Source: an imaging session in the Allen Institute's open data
# More glutamate, less firing: what running does to one neuron in visual cortex

When this mouse ran, the glutamate signal at the synapses of one neuron in its primary visual cortex rose by about 12%. Yet the neuron fired about 40% less often overall, keeping up its rate only during the stimulus that drove it best.

The content of the input changed more than its amount. In the still mouse, each synapse followed the screen poorly, and brief surges unrelated to the picture swept across the dendrites. In the running mouse those surges shrank to about half their size, and the synapses followed the picture more than twice as faithfully. Losing the surges may be one reason the cell fired less. Whether its remaining firing also followed the picture better is less clear. All of this comes from one neuron in one session.

## The cell and the experiment

A pyramidal neuron in cortical layer 2/3 collects thousands of excitatory synapses. Its basal dendrites spread around the cell body and are thought to receive mainly local and feedforward input. Its apical dendrites climb toward layer 1, where axons from other cortical areas and the thalamus also arrive.

This neuron's cell body lay 104 µm below the surface, near the top of layer 2/3, in an adult male mouse. Its spiny dendrites suggest a pyramidal cell. It carried a green glutamate sensor, iGluSnFR4f, which reports release at single synapses and fades in about 26 ms (Aggarwal et al., 2025, Nature Methods). It also carried a red calcium sensor, RCaMP3, which reported its own firing. Two depths were imaged together, about 200 times a second, for 65 minutes.

There were 52 usable release sites, called synapses here, although some may blend neighbouring contacts. Thirty-two lay at the depth of the cell body, roughly 20 to 110 µm from it, and are taken to be basal. Twenty lay 48 µm higher and are taken to be apical. All ten branch segments that bore them were assigned to this cell, though only three showed a clear calcium echo of its firing. Each synapse counts equally in the averages below, because glutamate reveals when a synapse is used but not how strong it is. Percentages describe the sensor's signal, not synaptic current. Inhibition is invisible.

The mouse had no task. It watched three film clips, shuffled versions of them, and five minutes of "zebra noise", a synthetic pattern of shifting stripes, five times each. It also saw drifting gratings in eight directions, 20 times each. It ran for half the session, typically at 40 cm/s, and stood still for 39% of it.

The neuron was sparing with its output. It produced 180 clear calcium events, or 2.9 a minute. These firing events are probably bursts or small groups of spikes, and single spikes may have been missed.

## Running raises the input but not the output

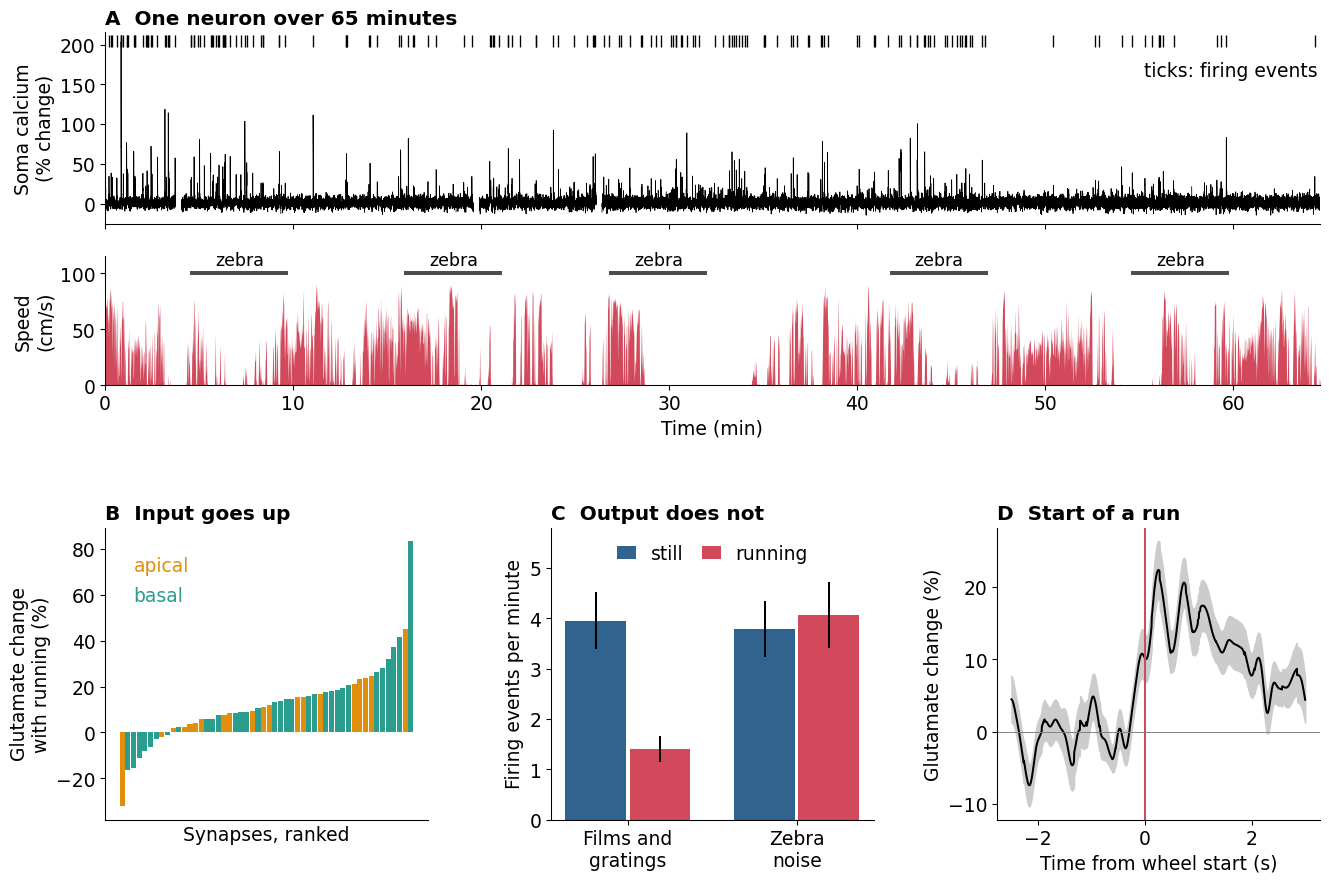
Running increased glutamate at 36 of the 52 synapses and reduced it at four (panel B). The average gain was 12% after allowing for stimulus and time in the session, and was similar on basal and apical branches. A small part may be optical, since the dendrites brightened by 3 to 5% in both colours. Individual synapses differed widely: one basal input gained 83%, while one apical input lost 32%.

The cell body went the other way, from 3.9 events a minute in stillness to 2.2 during running. Allowing for stimulus and time, the running rate was 0.58 of the still rate (approximate 95% interval 0.42 to 0.81). The loss depended on what was on the screen (panel C). During films, gratings and the grey gaps between them, firing fell from about 4.0 to 1.4 events a minute. During zebra noise it held up, at 3.8 when still and 4.1 when running. Zebra noise was also where running added most glutamate, 16% against 6% elsewhere.

Movement did not simply hide the events. The calcium signal was equally noisy in both states, and outside zebra noise the drop remained when only large events counted. Drift is a more serious concern. The cell body dimmed by 30% over the hour, and detected firing fell from 4.5 to 1.0 events a minute between the first and last quarters. But running cut firing by roughly 30 to 50% within each of the first three quarters, while the last held too few events to judge. Outside zebra noise, the drop also held within single showings and grating blocks.

On average, running enhances the visual responses of excitatory cells in this area. It also recruits all three major classes of inhibitory interneuron during visual stimulation (Pakan et al., 2016, eLife). In this neuron, added inhibition may have outweighed the added excitation. Consistent with that, the same measured input bought less output. At moments of below-average glutamate, the cell fired 3.0 times a minute when still and 1.1 when running. When glutamate was more than 40% above average, it fired about equally in the two states, 7.7 and 7.4 times a minute. Running removed mostly the firing that accompanied weak or moderate input.

## The input changes before the wheel moves

Across 57 starts from rest, glutamate was already 9% above its resting level in the last quarter second before the wheel turned (p = 0.004; panel D above). The rise was broad, with 39 of the 52 synapses leaning upward, and the movie frames on the screen did not account for it. Glutamate stood 16% above rest in the first second of running. By the third second the excess had fallen to 7%, even though the mouse was then going twice as fast. Part of that fall may reflect the sensor's background glow creeping up.

The neuron gave no clear sign of passing this signal on. It fired 11 times in the three seconds before these starts and nine times in the three seconds after.

An input that begins early and does not grow as speed builds looks more like a change of state than a speed reading. Axons releasing noradrenaline and acetylcholine in cortex are known to become active before walking begins (Reimer et al., 2016, Nature Communications), and they could excite the cells that supply this neuron. That is a guess. A shift of posture or gaze could also precede the first turn of the wheel.

## Running strengthens the visual signal and damps shared surges

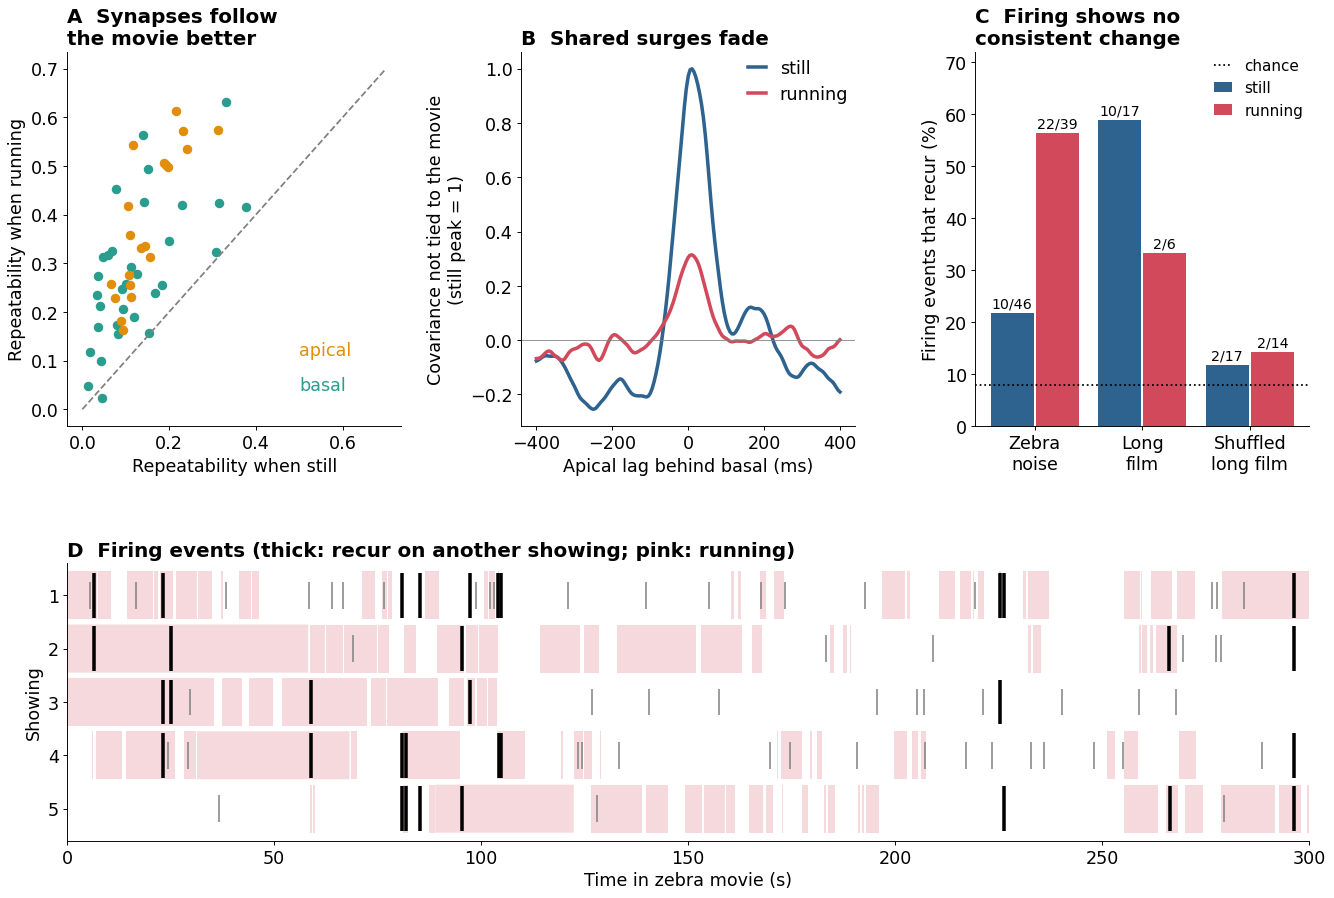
The largest effect of running was on how faithfully the synapses followed the screen. Repeatability here means the correlation between a synapse's glutamate on two showings of the same movie, in tenth-of-a-second steps. For identical stretches of zebra noise, the median was 0.12 when the mouse was still on both showings and 0.28 when it ran on both. Fifty-one of the 52 synapses improved (panel A). The advantage held for all ten pairings of the five showings, so slow drift cannot explain it. It also appeared in the longest natural film, where repeatability rose from 0.05 to 0.15.

The synapses improved by carrying more signal, not less noise. During zebra noise, the variance of the part that repeated with the movie tripled at the typical synapse. The part that did not repeat, which includes measurement noise, was unchanged.

Meanwhile a different kind of activity receded. In the still mouse, basal and apical glutamate rose and fell together in surges about 100 ms wide that did not repeat with the movie. The surges were a tiny part of any one synapse's activity, but being shared they would add up across thousands. Running cut their covariance by about 70% (panel B), roughly halving their amplitude. The corresponding correlation between the two sets of dendrites dropped from 0.14 to 0.04. It was lower during running in 10 of the 11 movie showings that held enough of both states. Shaking of the brain should have produced the opposite result.

The surges reached basal synapses about 10 ms before apical ones. That order would fit activity spreading upward through the cortex, though the lag is only two imaging samples long.

Running is known to quieten the background voltage fluctuations of visual cortical neurons and to make their responses more reliable (see Christensen and Pillow, 2022, Nature Communications). This session shows counterparts of both changes in the glutamate arriving at one cell. The probable cause is the surrounding network leaving its synchronous resting state and responding more strongly to the screen. The eyes could contribute too, since a wider pupil or a more consistent gaze during running would also improve repeatability. No eye measurements were available, so running and arousal cannot be separated.

## Particular movie moments fire the cell, running or still

The neuron often fired at the same moment of a movie on different showings. Fifteen moments of zebra noise fired it at least twice (panel D above). Matching events typically fell within 60 ms of each other in movie time, although the showings were separated by ten minutes or more.

During zebra noise, 22 of the 39 events fired while running (56%) recurred within 0.2 s of the same movie moment on another showing. Only 10 of the 46 events fired in stillness (22%) did so. Chance would give about 8% in either state.

Picture and state were entangled, however. Eleven of the 15 moments fell in the movie's first 110 seconds, where the mouse ran 62% of the time, against 25% later. Thirteen were seen in both states. They fired the cell on 57% of running passes and 33% of still passes, a suggestive difference only (p = 0.06). Over identical stretches of the movie, the cell body's calcium signal was about equally repeatable in the two states, at 0.13 and 0.12.

The films showed no advantage for running (panel C). In the longest one, 10 of 17 events fired in stillness recurred, against two of only six during running. In its shuffled version, recurrence was near chance in both states. The resting cell could therefore lock to a picture too, and the clear gain at its synapses was not clearly matched in its output.

Christensen and Pillow showed in a model that reducing voltage noise can, by itself, make a neuron fire less and respond more reliably. This cell fits the first half of that account. At rest, shared surges may help carry it over threshold. During running it would depend more on a picture that engages the right synapses, which zebra noise may have supplied more often than the other stimuli. Reduced surges and increased inhibition could both be at work, and the session cannot divide the effect between them.

## A few synapses forecast firing

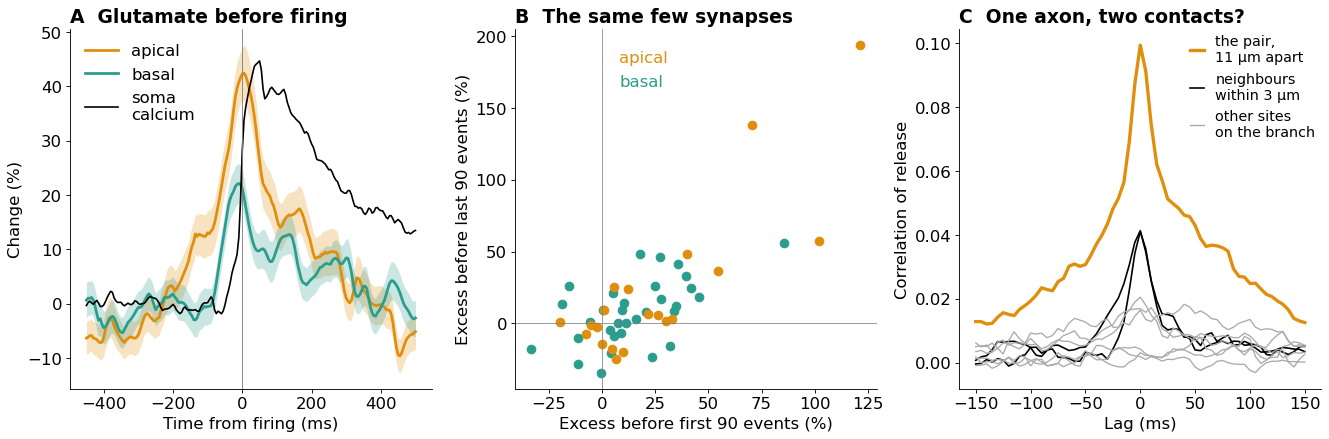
Firing followed a brief swell of glutamate (panel A). From 90 to 15 ms before the midpoint of the calcium rise, apical input was 25% above its usual level and basal input about 10% above. Around the moment of firing they peaked at 42% and 22%. Much of the swell was visual. On other showings of the same movie frames, apical input was still up by 15%.

The swell was very unevenly shared. About a dozen synapses were reliably more active before firing, and the other 40 showed no clear change. The leading synapses kept their place through the session (panel B). The best five from the first half of the events were 96% above their usual level before the later events, against 5% for the rest. The reverse comparison gave 80% against 12%. Four synapses made the top five both times, and the three strongest were apical.

This does not mean that the apical tree as a whole commands the cell. The typical apical synapse was not reliably a better predictor than the typical basal one. Without its three strongest members, the apical excess fell from 25% to about 10%. Prediction was also modest. All 52 synapses together ranked an unseen firing moment above a nearby ordinary moment 70% of the time, where chance is 50%.

Nor need the leading synapses cause the firing. They probably come from cells that share this neuron's visual preferences, and so act as markers for a much larger unseen group that becomes active with them.

## Two of those synapses may share an axon

Neighbouring synapses on this neuron mostly carried unrelated messages. For pairs 2 to 10 µm apart on a branch, the repeatable parts of their movie responses correlated at 0.06, no better than the 0.05 of randomly placed pairs.

One pair was a striking exception. Two sites 11 µm apart on an apical branch had almost identical movie responses, correlating at 0.97 once trial-to-trial noise is discounted. They also released together with a precision of a few milliseconds (panel C above). When one gave a large release, the other joined within 5 ms on 27% of occasions. The figure was 12% for moments 40 ms away and 4% for moments 400 ms away. Neighbours within 3 µm, close enough for their signals to blend, were coupled less than half as strongly, and the branch's other sites more weakly still. That argues against spreading glutamate or local movement.

The simplest explanation is one axon making two contacts, each of which releases on only some of its spikes. Two tightly synchronised axons remain possible, and only anatomy could decide. Both sites were among the five strongest forecasters of firing, although theirs was one of the branches without a clear calcium echo. A partner that shares the neuron's preferences may thus have gained a double connection, though one pair cannot establish a rule.

## Gratings drive the synapses, but their signals largely cancel

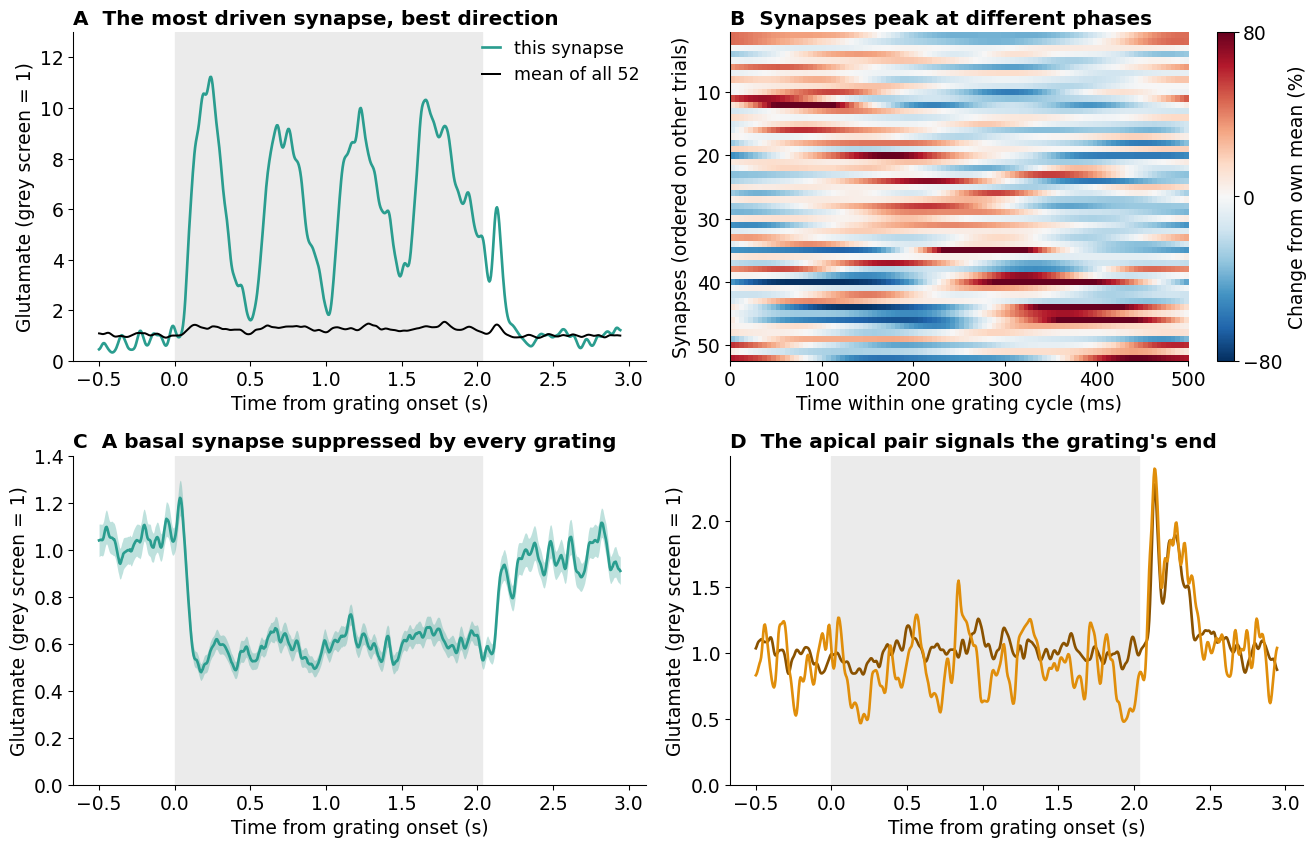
Gratings were a poor stimulus for the cell, which fired six times over 160 presentations. Its synapses were far from indifferent. Thirty-five of the 52 distinguished among directions. Their best direction raised glutamate to a median of 1.6 times the grey-screen level, and to more than six times in the strongest case (panel A). Fifty followed the passing bars at the grating's rhythm of two cycles a second.

Little of this survived addition. The synapses preferred different orientations and peaked at different points of the cycle (panel B). Their summed rhythm was 21% of what perfect alignment would give, close to the 18% expected from random timing, although apical synapses alone were somewhat better aligned. Mean glutamate rose by only 6% across all gratings, and by 20% for the best direction (28% with each synapse scaled to its own grey-screen level, as in panel A). This probably helps explain why well-tuned inputs left the cell nearly silent.

Some inputs worked in reverse. Taking all directions together, gratings excited 22 synapses and suppressed six, all six on basal branches. Three of those were also lower than on blank trials. The clearest lost 40% of its signal, about equally for every direction and whether or not the mouse ran (panel C). Its fall was half complete 90 ms after the grating appeared, shortly after the excited synapses reached half their rise at 70 ms.

Cells suppressed by any high-contrast pattern are a known minority in the visual system, and in this cortical area many are inhibitory interneurons (Millman et al., 2020, eLife). Here the same message arrived through an excitatory synapse. Its speed and indifference to orientation would suit a thalamic source, but that is a guess.

The suspected shared-axon pair did something else again. Both sites changed little on average during gratings, then jumped to about 2.5 times their preceding level 105 ms after the grating vanished (panel D). Two of the neuron's best predictors were thus barely engaged by the standard test of visual tuning until it ended.

## What this neuron suggests

Average glutamate was a poor guide to this cell's output. Gratings strongly modulated single synapses and hardly fired it. Running added glutamate and, outside zebra noise, reduced its firing. What went with firing was a brief coincidence, marked by a small and stable set of inputs. Judged by its rate alone, this neuron would be classed as suppressed by running. Yet running was when its synapses told it most about the screen.

